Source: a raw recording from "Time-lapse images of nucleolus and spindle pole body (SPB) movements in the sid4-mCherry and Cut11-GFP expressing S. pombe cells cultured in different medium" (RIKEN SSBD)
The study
Live Schizosaccharomyces pombe expressing Cut11-GFP and, according to the archive, Sid4-mCherry were grown in five media (YEA with 3% glucose, YEA with 0.04% glucose, YEA with 3% glucose plus NH4Cl, EMM, EMMG) to study how nutrients affect movements in the nucleus. Each medium was imaged on a single day.

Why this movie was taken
It is one of several fields of cells in low-glucose YEA (0.04%); YEA with 3% glucose is taken as the reference. Grey is Cut11-GFP, marking the nuclear envelope. There is no red channel, so the nucleolus and spindle pole body have no marker of their own. Spinning-disk confocal, single panel, 61 time points 30 s apart, 0 to 30 min; 0.16 µm per pixel, field about 82 µm wide. Each frame is a maximum projection of 41 planes 0.2 µm apart, lightly smoothed, so depth is lost and envelopes can look like mottled discs. Contrast is fixed, with no bleaching or drift correction. Ten wholly black frames are missing files. Cell bodies show only as faint background. No stimulus is recorded; temperature and time in the medium are unknown. The field was not chosen for any event.

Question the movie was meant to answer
How, if at all, do nuclei and their envelopes move or change shape over 30 min in low glucose?

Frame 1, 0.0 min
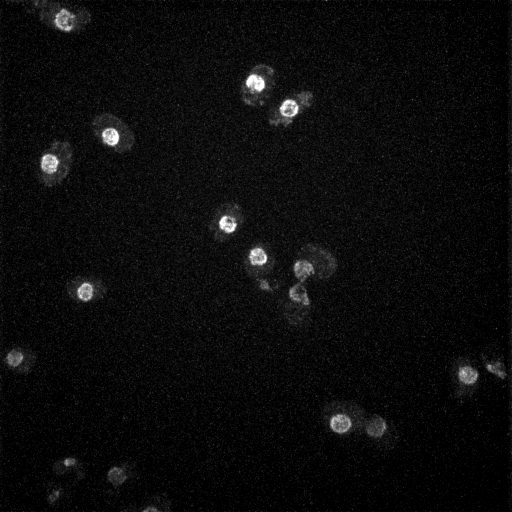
The nucleus of fission yeast stays enclosed by its envelope even through mitosis. Cut11, a membrane-spanning nucleoporin related to Ndc1, sits in nuclear pore complexes across that envelope and, from other work, also helps seat the spindle pole body in it during mitosis. In well-fed interphase cells, microtubule bundles attached to the envelope push against the cell tips and keep the nucleus near the middle, jostling and denting it. This movie asks how much of that motion and shape change persists at 0.04% glucose, where less energy may be available for microtubule turnover and membrane growth.

Most cells appear to be in interphase: each has one compact, roughly round nucleus about 3 µm across, and none shows the stretched or dumbbell envelope of anaphase. The mottling is probably pore-rich patches on the upper and lower surfaces, projected together. The cells are short and rounded, about 7–9 by 5 µm. Low glucose shortens fission yeast in other work, but rounding is there tied to nitrogen starvation (PMC3203466), so its cause here is open. Several cells hold their nucleus close to one side. One bright nucleus near the top looks two-lobed. Two closely neighbouring nuclei are joined by a thin Cut11 thread across the cell contact, and the lower one is drawn into a short corner on its far side. A few cells have only small, irregular Cut11 clumps, perhaps collapsed nuclei in sick cells. Cut11 level varies widely between cells. Whether any nucleus is moving cannot yet be judged.

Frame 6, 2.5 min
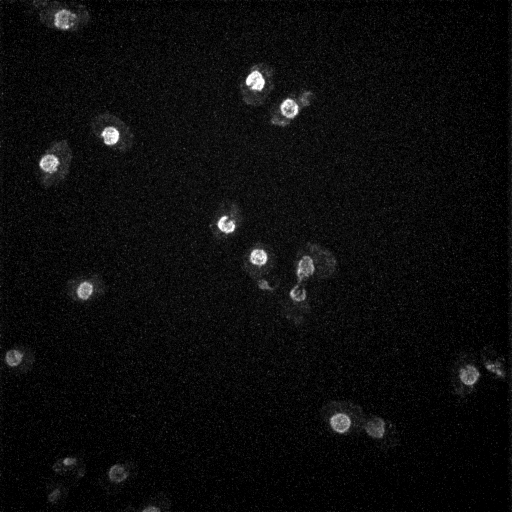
Most nuclei hold their place within the cell over 2.5 min, while a few envelopes change shape strongly, so low glucose has not frozen the system. The clearest case is the close pair in adjoining cells. The upper nucleus starts round but already tied to its neighbour by a thin Cut11 thread. By 1.0 to 1.5 min its near side tapers into that thread, and by 2.5 min it is clearly elongated, about 4.5 µm long. The lower one loses its angular corner and becomes a small, round cup. Localized pulling or pushing by microtubules, or squeezing between vacuoles, could do this. Both nuclei sit near the cell contact, so a mating pair is possible, but the projection cannot show whether the thread is continuous envelope or two overlapping tips.

The central nucleus has a Cut11-poor patch that opens into its rim, seems to close, then opens again, leaving a C shape. A pore-poor region rotating to the edge, such as the one over the nucleolus in other work (PMC8967992), or a dent from a vacuole is more likely than a torn envelope. The bright two-lobed nucleus becomes more compact with a notch, so its lobes were probably not a stage of division.

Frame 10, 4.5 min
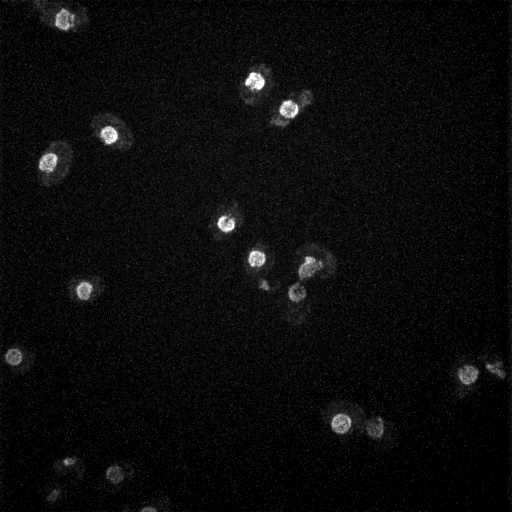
The paired nuclei let go of their drawn-out shape, which shows that at least some envelopes here deform reversibly under local force. From 3.0 to 4.0 min they point narrow tips at each other across the cell contact. By 4.5 min the tips have shrunk back, and the lower nucleus has rounded into a closed ring. Over that same half minute the upper one pushes out two lobes on the side away from its neighbour, after flattening on one flank at 4.0 min. Such a quick switch suits microtubules or a neighbouring organelle pushing on a slack envelope better than membrane growth. If this is a mating pair, the nuclei show no sign of fusing so far.

The central nucleus closes its C, leaving a Cut11-poor spot inside a nearly complete rim. That further favours a turning pore-poor region or a shifting dent over a torn envelope. Most other nuclei stay round and in place, so large deformation remains confined to a few cells.

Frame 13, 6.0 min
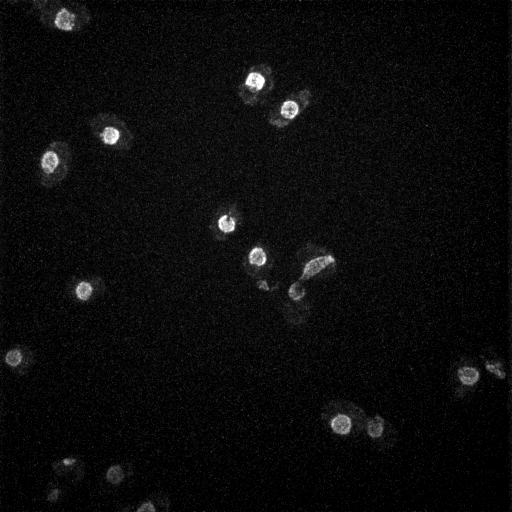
The upper nucleus of the close pair is being drawn out along one axis, as if pulled at both ends. At 5.0 min its two lobes give way to an extension away from its partner. By 5.5 min it is a smooth spindle reaching the far side of its cell, and it keeps that shape at 6.0 min, about 6 µm long. A thin tail again spans the gap to the lower nucleus, now an open cup, so the release I described at 4.5 min was only temporary.

One end held near the cell edge and tapering this way suits microtubules pulling through the spindle pole body, as dynein does in mating and meiotic cells in other work. A mating pair is therefore more plausible, but unproven. Intranuclear microtubules pushing outward could also stretch it, and the bright tip may be a pole or just folded envelope.

The central nucleus reopens its Cut11-poor notch, again favouring a recurring dent or turning patch. Most others stay compact and in place.

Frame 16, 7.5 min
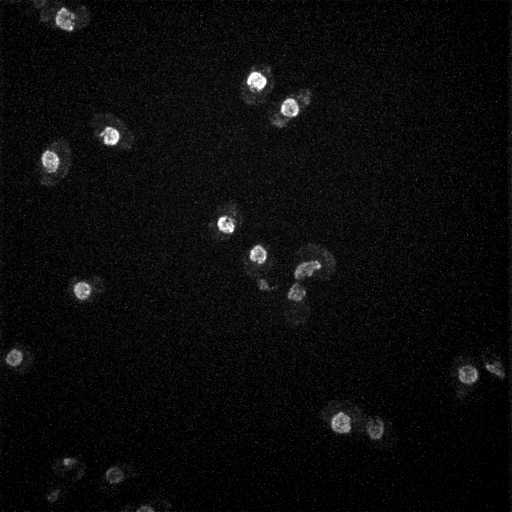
The stretched upper nucleus of the close pair loses its hold at the far cell edge, recoils and shifts back toward its partner, so the force drawing it out was brief. By 6.5 min its far end has become blunt and pulled inward, while the tail toward the lower nucleus persists. At 7.0 min the bulk of the nucleus sits nearer the partner and a narrower arm again reaches away. By 7.5 min the nucleus is a bent, lobed body about 5 µm long, with the thin tail no longer evident.

Letting go and then partly re-extending suits microtubules that catch, pull and detach, or push and then shrink. It recalls the nuclear sweeping of meiotic cells in other work, but that normally follows nuclear fusion, and one reversal cannot establish it. The bright tip is lost as tension falls, yet a bright Cut11 spot marks the arm's end again at 7.0 to 7.5 min. It may be bunched envelope or clustered pores at the point of force; it cannot be read as a spindle pole. The lower nucleus changes from a cup to a filled, angular shape, with no sign of fusion.

The central nucleus closes its notch again, leaving an internal Cut11-poor spot. Most others only dent slightly in place.

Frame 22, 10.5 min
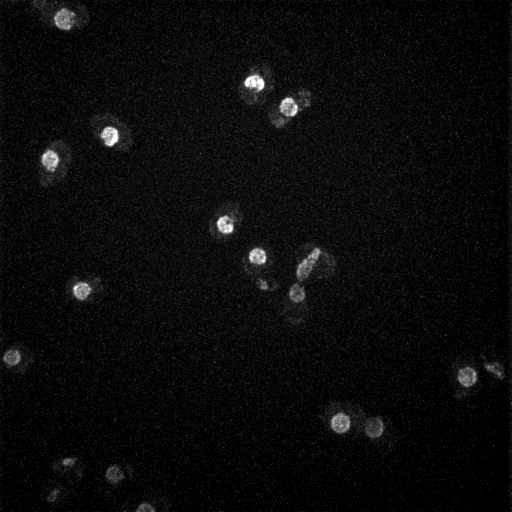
The upper nucleus of the close pair goes through a second cycle of relaxing and stretching, so the force on it recurs. From 8.0 to 8.5 min it shortens to a bean, and by 9.0 to 9.5 min it curls into a notched hook. By 10.5 min it is again a tapered body about 6 µm long, with its narrow end at the far cell edge. This stretch took a minute at most, which again suits microtubules pulling or pushing better than membrane growth.

The lower nucleus is also pulled or pushed. At 8.0 to 8.5 min it sends a short arm away from its partner into its own cell, lengthening from about 3 to 4 µm. The arm is gone by 9.0 min, when the nucleus instead draws a tail toward its partner, and it rounds up as the upper one extends away. The tail could be a tether under tension, but the outward arm needs a force within the lower cell. The two still look unfused.

Elsewhere, the cupped nucleus in the lower right pair rounds out, while the bright two-lobed one flattens into a notched cap. These smaller dents, probably from vacuoles or microtubules, reshape nuclei that barely move.

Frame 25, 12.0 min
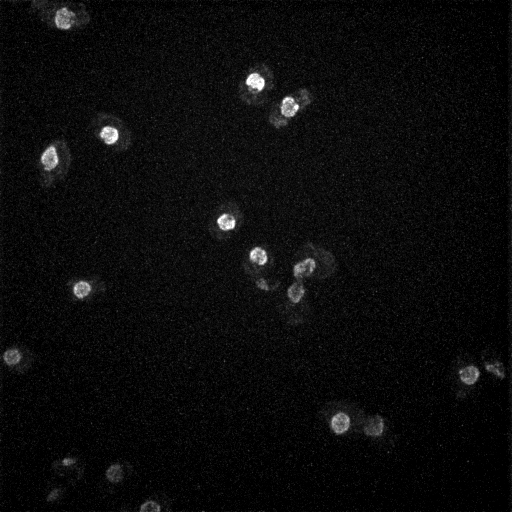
The upper nucleus of the close pair ends its second stretch, so the force extending it is again temporary. At 11.0 min it is still a smooth spindle reaching the far side of its cell. By 12.0 min the far end has withdrawn, leaving a bent, notched body about 4 µm long near its partner. Losing about a quarter of its length within a minute suits detachment or shrinkage of microtubules, whether they had been pulling or pushing. The envelope probably folds as it shortens, because its surface area can hardly be removed that fast. The lower nucleus changes from round to elongated toward its partner as the upper one recoils, so the two still deform together, without visible fusion.

A nucleus in a separate cell on the left lengthens slightly and tapers toward the nearby cell end from 11.0 min. A local push or pull may therefore act outside the pair too. The central nucleus briefly reopens its notch, then becomes angular; most others hold position.

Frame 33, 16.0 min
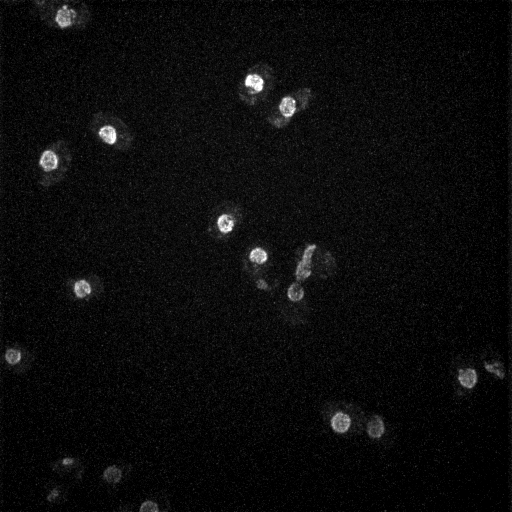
The upper nucleus of the close pair enters a third stretch, so the force on it keeps returning. From 12.5 to 14.0 min it is a compact body without a long arm. At 14.5 min it tapers at both ends, and by 15.0 min it is a narrow club about 6 µm long, with its bulk near the partner and a thin, bright-tipped arm at the far cell edge. It stays stretched until 16.0 min. The three extended phases come roughly 5 min apart, hinting at a cycle. A leading tip with the bulk trailing suits pulling at one point, perhaps the spindle pole body, though microtubules pushing from inside could draw out a similar arm.

The lower nucleus tapers toward its partner at 14.5 min, then rounds into a closed ring while the upper one remains stretched. Any link between them is therefore intermittent, and fusion is still not evident.

The tapered nucleus on the left rounds up, so its deformation was also reversible. Most others stay compact and in place.

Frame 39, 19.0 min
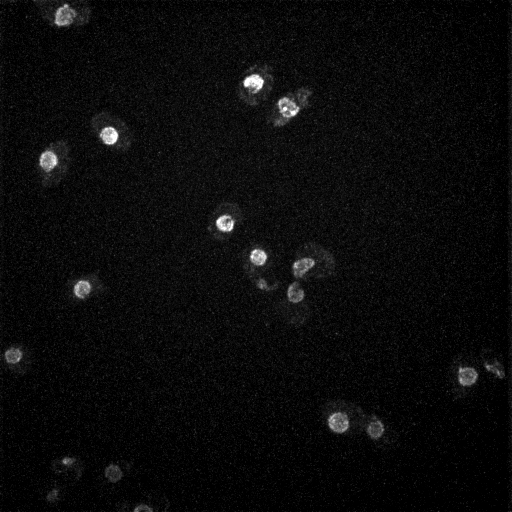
The upper nucleus of the close pair loses its third stretch almost at once, again pointing to a pull or push that is suddenly released. Between 16.0 and 16.5 min it drops from about 6 to 4.5 µm and crumples, with bright knots where the arm had been. This supports the idea that excess envelope folds when tension falls. From 17.0 to 18.0 min it is a notched hook whose short arm bends sideways into the cell's wider part, so the force, or the slack arm, has changed direction. By 18.5 to 19.0 min it is a smooth bean about 4 µm long. A fourth stretch near 20 to 21 min would strengthen the suggested cycle. The lower nucleus stays near the contact, slightly tapered toward its partner, with no visible fusion.

The bright two-lobed nucleus remains a cap with a hollow underside, perhaps pressed by a vacuole. Its neighbour reorganizes its pores: it is a narrow oval at 16.5 min, turns angular, and by 19.0 min carries two bright Cut11 spots about 1.6 µm apart. In other work, pore clusters gather near the spindle poles in mitosis (PMC8967992), so it may be entering division, though clusters alone do not prove it.

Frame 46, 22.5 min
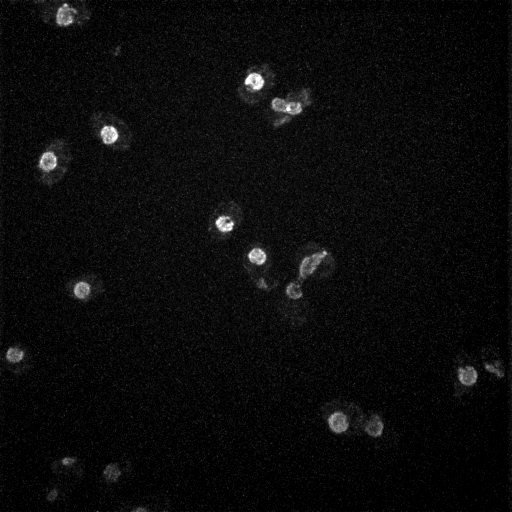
The nucleus beside the bright notched one may be dividing. It is elongated by 20.0 min, about 4 µm, reaches 4.4 µm at 21.0 min, and by 22.5 min is a dumbbell about 5 µm long that has narrowed to about 2.2 µm. In other work a growing spindle stretches the closed envelope this way. Its two bright Cut11 spots do not move apart with the ends, however; they stay in the middle and one lobe, and the clearest one ends near the waist. They are therefore more likely pore clusters than separating spindle poles. Elongation also began across the cell's long axis. Lobing by external pressure remains possible; continued separation of the lobes would favour anaphase.

The lower nucleus of the close pair again forms its own arm: a point at 20.0 min becomes a stalk with a bright knob at 20.5 min, directed into its own cell, and is gone by 21.0 min. The upper nucleus stays a compact bean meanwhile, so each cell can deform its own nucleus. The upper one bends into a bright-tipped hook at 21.0 min, retracts, then enters a fourth stretch at 22.5 min, about 6 µm long. The force recurs, but later than I predicted, which weakens a regular 5 min cycle. Most others hold position.

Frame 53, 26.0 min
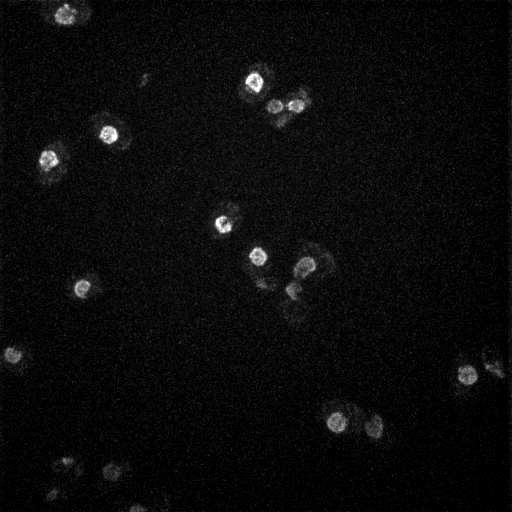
The nucleus beside the bright notched one resolves into two compact, closed bodies. This favours nuclear division over pressure from vacuoles, since a dented nucleus should spring back. The whole figure lengthens from about 4.9 µm at 22.5 min to 5.4 µm at 24.5 min and 5.9 µm at 26.0 min, with a gap opening only after 24.5 min. A bright Cut11 spot stays at the waist, then on the inner edge of one body, perhaps envelope gathered at a pinching bridge; Cut11 pores do sit in the anaphase bridge in other work (PMC8967992). Two overlapping nuclei drifting apart is now a weak alternative, because the nucleus was a single round disc wider than either body for the first 15 min. Elongation is slow, about 0.3 µm/min. No bright dots mark the outer ends, but Cut11 clusters are not always polar in dividing cells, so this says little.

The upper nucleus of the close pair loses its fourth stretch. Its arm crumples into bright knots by 23.5 min, one knot folds against the body at 24.0 min, and a bean about 4 µm long remains at 26.0 min. This again suits slack envelope folding after release. The lower nucleus becomes angular, without visible fusion. Most others stay in place.

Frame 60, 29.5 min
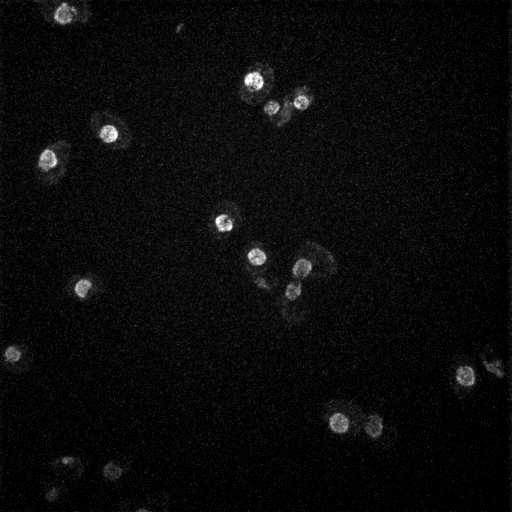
The two bodies beside the bright notched nucleus keep moving apart and round up, which strengthens the case that one nucleus divided. Their centres go from 3.3 µm apart at 26.0 min to 3.8 at 27.0, 4.5 at 28.5 and 4.8 at 29.5 min. Each body is now about 2.4 µm across, near what halving the volume of a 3 µm nucleus would give. A small Cut11 spot lingers between them, clear at 26.5 and 28.5 min and faint at 29.5 min. In other work, pore complexes gather and come apart at the anaphase bridge, so this may be its remnant. The separation, about 0.4 µm/min, is slow: three dividing nuclei in 3% glucose fields of this dataset lengthened at 0.6–0.9 µm/min and drew out a long Cut11-lined bridge, which is missing here. The dimmer body also comes to lie at or beyond the faint outline of its cell, unlike an ordinary division along a rod, so this division may be abnormal.

The upper nucleus of the close pair relaxes from a bean to a 3.5 µm oval. No fifth stretch is visible, though missing frames could hide a brief one. Its partner rounds into a separate ring, so fusion remains unseen. The central nucleus reopens its notch reversibly; most others stay compact and in place.

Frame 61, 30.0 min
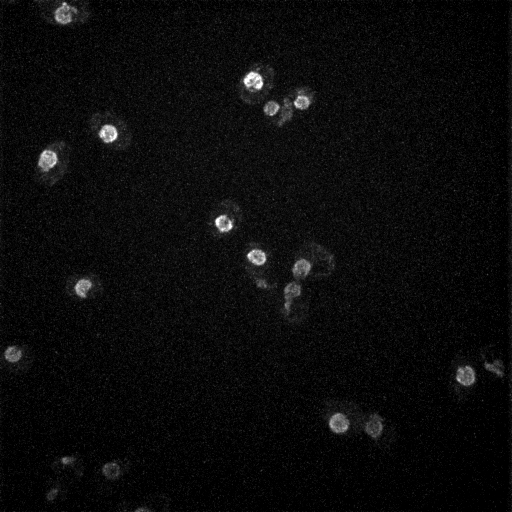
The lower nucleus of the close pair throws out its own arm again, longer than before, which confirms that its cell generates a deforming force independently. Within 30 s it goes from a compact body to one with a thin, bright-tipped extension about 2.5 µm long, pointing into its own cell and away from its partner, as at 8.0 to 8.5 and 20.0 to 20.5 min. The upper nucleus stays a relaxed oval, so a tether pulled by that nucleus cannot explain this arm. Microtubules pulling at one point, or pushing from inside, fit the speed. The movie ends before any recoil, and fusion is still not visible.

The two presumed daughter nuclei are now about 5.0 µm apart, so separation has probably not stopped. The central nucleus closes its notch again, while a nucleus in a separate cell toward the left shows a similar notch, so this behaviour is not confined to one cell.

Over 30 min in low glucose, most nuclei barely travel and only dent reversibly, while the close pair shows that strong, rapid envelope deformation remains possible. Whether glucose affects this needs the 3% reference.

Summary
The fission yeast nucleus keeps its envelope throughout the cell cycle, so forces from microtubules and neighbouring organelles show up as movement and shape change of the Cut11-marked envelope. From 0 to 30 min most nuclei stay compact and in place, with small reversible dents. The central nucleus repeatedly opens and closes a Cut11-poor notch. In a closely apposed pair, linked on and off by a thin Cut11 thread from the start, the upper nucleus is drawn out to about 6 µm four times (about 5.5–6, 10.5–11, 15–16 and 22.5 min), and each time shortens and crumples within minutes before relaxing to an oval. The lower nucleus sends its own arm away from its partner three times (8–8.5, 20–20.5 and 30 min). Pulling or pushing by microtubules probably causes this, with slack envelope folding on release, but no microtubules are marked. Beside the bright notched nucleus, another gathers two Cut11 spots by 19 min, elongates from 20 min, is dumbbell-shaped at 22.5 min, and by 30 min is two round bodies 5.0 µm apart, probably a division.

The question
The movie answers partly. Comparing 0 and 30 min, most nuclei shift about 1 µm or less, and after removing the shared drift the median is only 0.3 µm. In two 3% glucose fields of this dataset the same measure gives about 0.6 µm, with many more dividing cells, while the typical 30 s jitter is nearly equal (0.09 against 0.10 µm). This suggests less sustained travel in low glucose, but the cells also differ in shape and division, and each medium was imaged on one day. Brief dents and tapers reverse, as in the left nucleus at 12 min and the central notch at 6 and 22.5 min. Strong reversible deformation is confined to the close pair (6, 20.5, 22.5 and 30 min), and lasting change to the presumed division (22.5 and 30 min). Projection hides vertical motion, and missing frames or 30 s sampling could hide fast oscillation.

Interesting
1. The paired nuclei stretch repeatedly, each in its own cell, without visible fusion. This could be horsetail-like pulling in mating cells whose nuclei have not fused, or microtubules pushing from inside. Mating normally needs nitrogen starvation (PMC3673945), which rich medium should prevent, so it is a guess. I am sure of the stretching, unsure of its cause; the timing is irregular. Imaging Sid4 with tubulin, removing dynein, and depolymerizing microtubules would separate these, and a cell-wall or membrane stain would show whether the cells have fused.

2. The presumed daughter nuclei separate at only 0.3–0.4 µm/min, against 0.6–0.9 µm/min of elongation in three divisions in 3% glucose fields, and without the long Cut11-lined bridge seen there. One is dimmer and lies at or beyond its faint cell outline. Low energy could slow the spindle, a small cell may simply elongate its spindle more slowly (PMC6391065), or the spindle could be faulty. Division is likely, the cause a guess. Tubulin and histone markers, and anaphase rates compared between glucose levels in cells of matched size, would test this.

3. The central nucleus's notch recurs while the nucleus stays put, and another cell shows a similar notch. A vacuole may dent the envelope, or a pore-poor patch, such as the one over the nucleolus (PMC8967992), may turn into view. I am confident that it recurs, but not of the mechanism. Unprojected stacks with vacuole, nucleolus and second envelope markers would tell.

